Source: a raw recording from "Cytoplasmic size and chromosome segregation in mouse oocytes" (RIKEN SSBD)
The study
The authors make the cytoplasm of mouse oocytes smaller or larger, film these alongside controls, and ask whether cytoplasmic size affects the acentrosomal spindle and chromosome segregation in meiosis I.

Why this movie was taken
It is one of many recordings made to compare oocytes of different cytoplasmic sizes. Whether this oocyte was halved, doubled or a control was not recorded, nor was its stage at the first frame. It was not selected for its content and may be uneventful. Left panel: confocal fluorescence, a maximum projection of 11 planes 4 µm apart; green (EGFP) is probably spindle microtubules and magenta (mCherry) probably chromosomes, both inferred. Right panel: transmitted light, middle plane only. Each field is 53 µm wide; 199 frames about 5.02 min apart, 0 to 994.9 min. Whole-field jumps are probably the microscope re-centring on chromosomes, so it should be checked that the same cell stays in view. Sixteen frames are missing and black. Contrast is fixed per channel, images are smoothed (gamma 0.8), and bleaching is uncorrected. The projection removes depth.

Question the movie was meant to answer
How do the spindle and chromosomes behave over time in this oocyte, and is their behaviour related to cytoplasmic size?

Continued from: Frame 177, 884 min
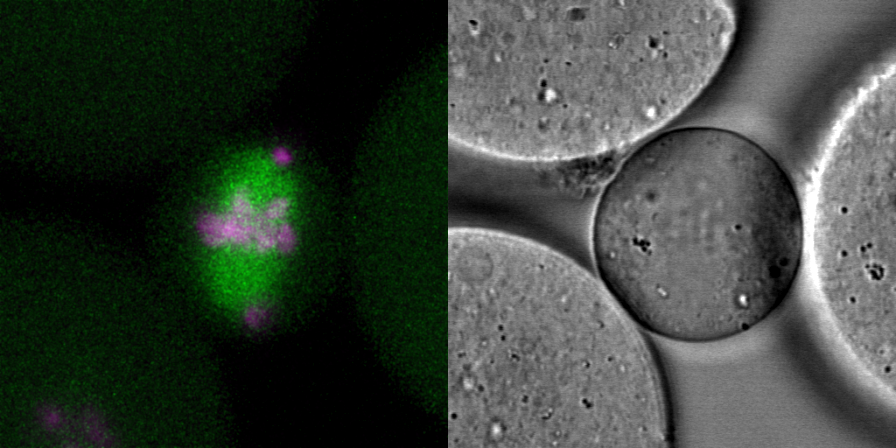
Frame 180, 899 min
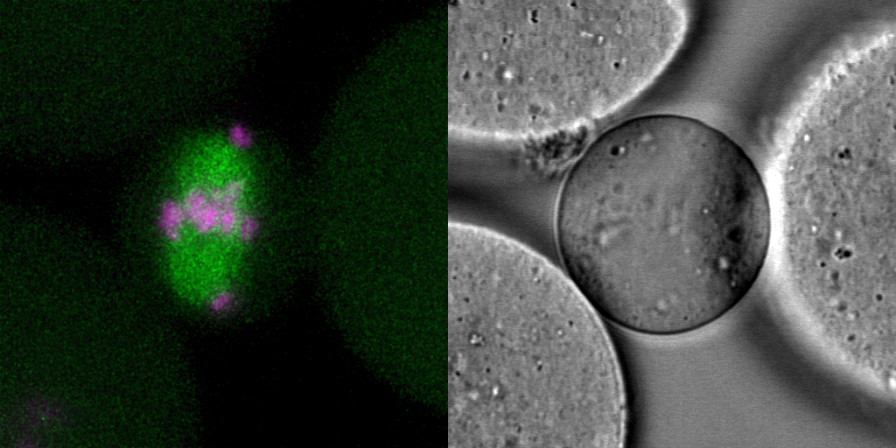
The polar body still holds a near-metaphase meiosis II spindle without separating its sisters. Its two outlying chromosomes stay at opposite ends, about 19–20 µm apart, in every frame. Neither moves inward over these 15 min while most chromosomes keep the mid-spindle band, so faulty attachment, probably mono-orientation or loss of effective attachment, persists at both poles; whether it is permanent cannot be judged from so short a stretch. The band looks slightly tighter and its bodies more distinct by 899 min, but the change is small enough for rotation or focus to explain. The steady length, absence of a furrow and round 25 µm outline fit a continued delay, though not its cause.

The spindle swings about 20° by 889 min, holds through 894 min, then returns by 899 min, so it rocks rather than turning progressively. A dark granule group appears to shift around the cell with it, but granules change too much between frames here to tell rolling of the whole polar body from spindle rotation inside it.

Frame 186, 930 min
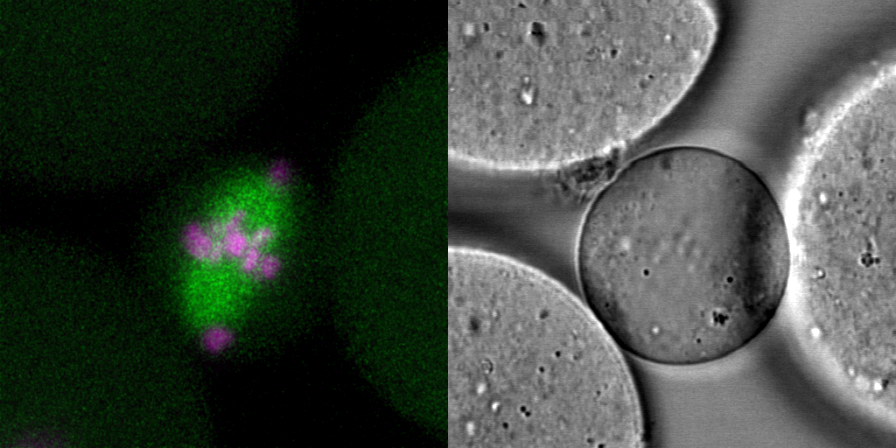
The polar body remains held in its near-metaphase meiosis II state, now more than 150 min after most chromosomes first gathered at mid-spindle. The two outlying chromosomes stay at opposite spindle tips in every frame, neither returning to the band nor being followed by other chromosomes. Their separation reads about 20–21 µm; that small increase is within what tilt could produce, so it is not evidence of anaphase B. No sisters visibly separate and no furrow forms. The band looks looser and its bodies more distinct by 930 min, more likely from rotation than lost alignment, since it stays roughly perpendicular to the spindle.

The spindle rocks within about 10° until 925 min, then turns roughly another 10°. A granule cluster near the cortex, if it is the same one throughout, swings back and forth in step with it. This strengthens the case that spindle and cytoplasm turn together, as in whole-cell rolling, although a granule nearer the centre does not follow the last turn.

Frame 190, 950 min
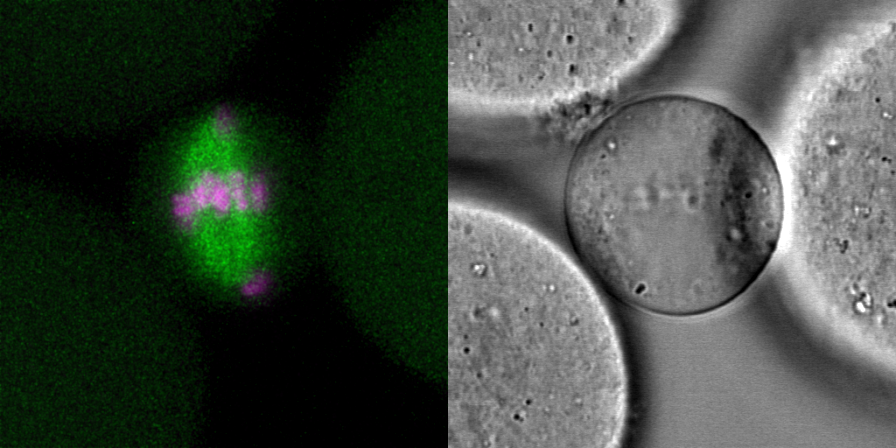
The polar body stays held in its near-metaphase meiosis II state, but one of its two polar chromosomes begins to leave its pole while the spindle makes a fast turn. The line joining the outlying chromosomes swings about 25° between 930 and 935 min, goes a few degrees further by 940 min, then holds. The granule pattern around the spindle turns the same way by a similar angle in that first step and also settles afterwards. This further supports spindle and cytoplasm turning together, probably as the loosely held cell rolls.

The chromosome band turns with the spindle and looks narrow at 935–940 min, looser at 945 min and narrow again at 950 min. Such reversals fit changing tilt better than lost and regained alignment. One outlier stays about 11 µm from the band throughout. The other lies about 9.5–10 µm out until 940 min, then 9 µm at 945 min and 8 µm at 950 min, dimming as it goes. A tilt should have shortened both distances, so this is probably the start of inward movement, with a change of depth. No sister separation or furrow appears, so the delay persists.

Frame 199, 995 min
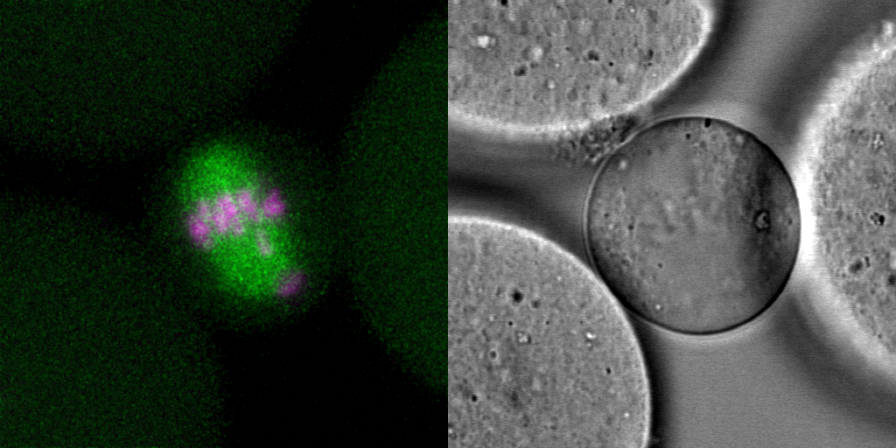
The polar body ends the recording still in meiosis II, after one of its long-held polar chromosomes has rejoined the mid-spindle band. That outlier lies about 7 µm from the band at 955 min, touches the band's edge at 960 min, and from 965 min its spindle tip is bare. Because the other outlier keeps its distance, this is very probably late congression, after attachment correction, and not overlap.

The other outlier stays at its pole, about 10–11 µm from the band. On that same side another body eases out of the band, from about 3 µm at 980 min to 5 µm at 995 min, so a chromosome may be losing alignment even as one is regained.

The spindle rocks back and forth: about 15–20° one way by 960 min, about 30° back by 970 min, then nearly 40° the first way by 985 min and partly back again. The granule pattern turns with most of these swings by nearly the same angle, which strongly favours rolling of the whole cell over a spindle turning inside it. No sister separation or furrow appears. Cytoplasmic size remains unrecorded, so this movie alone cannot link it to these defects.

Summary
Mouse oocytes resume meiosis by dismantling the nucleus, building a spindle without centrioles, aligning bivalents and separating homologues into a large oocyte and a small polar body. This oocyte lost its germinal vesicle by 10 min, had microtubules around its chromosomes by 35 min and reached a 31–33 µm spindle by about 85 min. Most bivalents congressed between 126 and 191 min, but some were again near a pole at 271 and 377 min as the spindle turned. The spindle settled near the cortex between about 270 and 380 min. A continuous band held at 437–442 min, homologues began to part at 447 min, and a polar body was nearly cut off by 462 min. Cytokinesis narrowed a midbody bridge through 492 min while the chromosome sets reached about 31 µm apart. By 548 min both cells were building meiosis II spindles without re-forming nuclei, the oocyte first. From 588 min the recording follows the polar body. Its chromosomes stayed scattered until about 668 min, then mostly held a mid-spindle band from 774 min, with exchanges between band and poles. Sisters had not visibly separated by 995 min. Probably checkpoint signalling or cytostatic arrest held it there.

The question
Partly. The movie shows meiosis I behaviour well: early bipolar elongation (35–85 min), slow and reversible alignment (126–437 min), and segregation with no lagging chromosomes in the midzone (447–467 min). Equal segregation could not be counted. It does not answer the link to cytoplasmic size, because the treatment is unrecorded and no comparison cell of known treatment is available. The roughly 57 µm diameter is below the 70–80 µm usual for mouse oocytes (PMC4728387) and about what halving a 72 µm oocyte would give, but two other recordings of the set show oocytes only slightly larger, so a naturally small oocyte remains possible. Frames from 588 min report on the polar body in meiosis II and should not be counted as the oocyte's spindle.

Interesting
First, the polar body kept a bipolar, roughly 20 µm spindle and a partial plate for hours. A polar body in another recording of the set also holds a bipolar spindle with a mid band and a body near each tip until that movie ends, so this is not a freak of one cell. It may retain high Cdk1 activity and cytostatic factor. The persistence is clear, the cause a guess; a cyclin B reporter or Emi2 depletion would test it.

Second, chromosomes went both ways on that spindle. One left the band and reached a pole between 794 and 819 min, then stayed there for nearly three hours; another, at the opposite pole since 774 min, moved back into the band between about 945 and 965 min. Attachment correction may still work, but incompletely. The movements are fairly certain because the opposite outlier kept its distance each time; the cause is not, and kinetochore tracking, Mad2 imaging and Aurora inhibition would help.

Third, the polar body was large, about 25 µm wide or roughly 8% of the starting volume, after anaphase began with the spindle roughly parallel to the cortex and 11 µm from it. In other mouse oocytes, most spindles enter anaphase perpendicular to the cortex, and spindle movement after anaphase onset limits polar body size (PMC6168559). A sideways spindle that furrowed within about 15 min may have had little time for that movement. The size is fairly certain, the cause tentative; actin imaging and volume measurements across halved, control and doubled oocytes would test it.

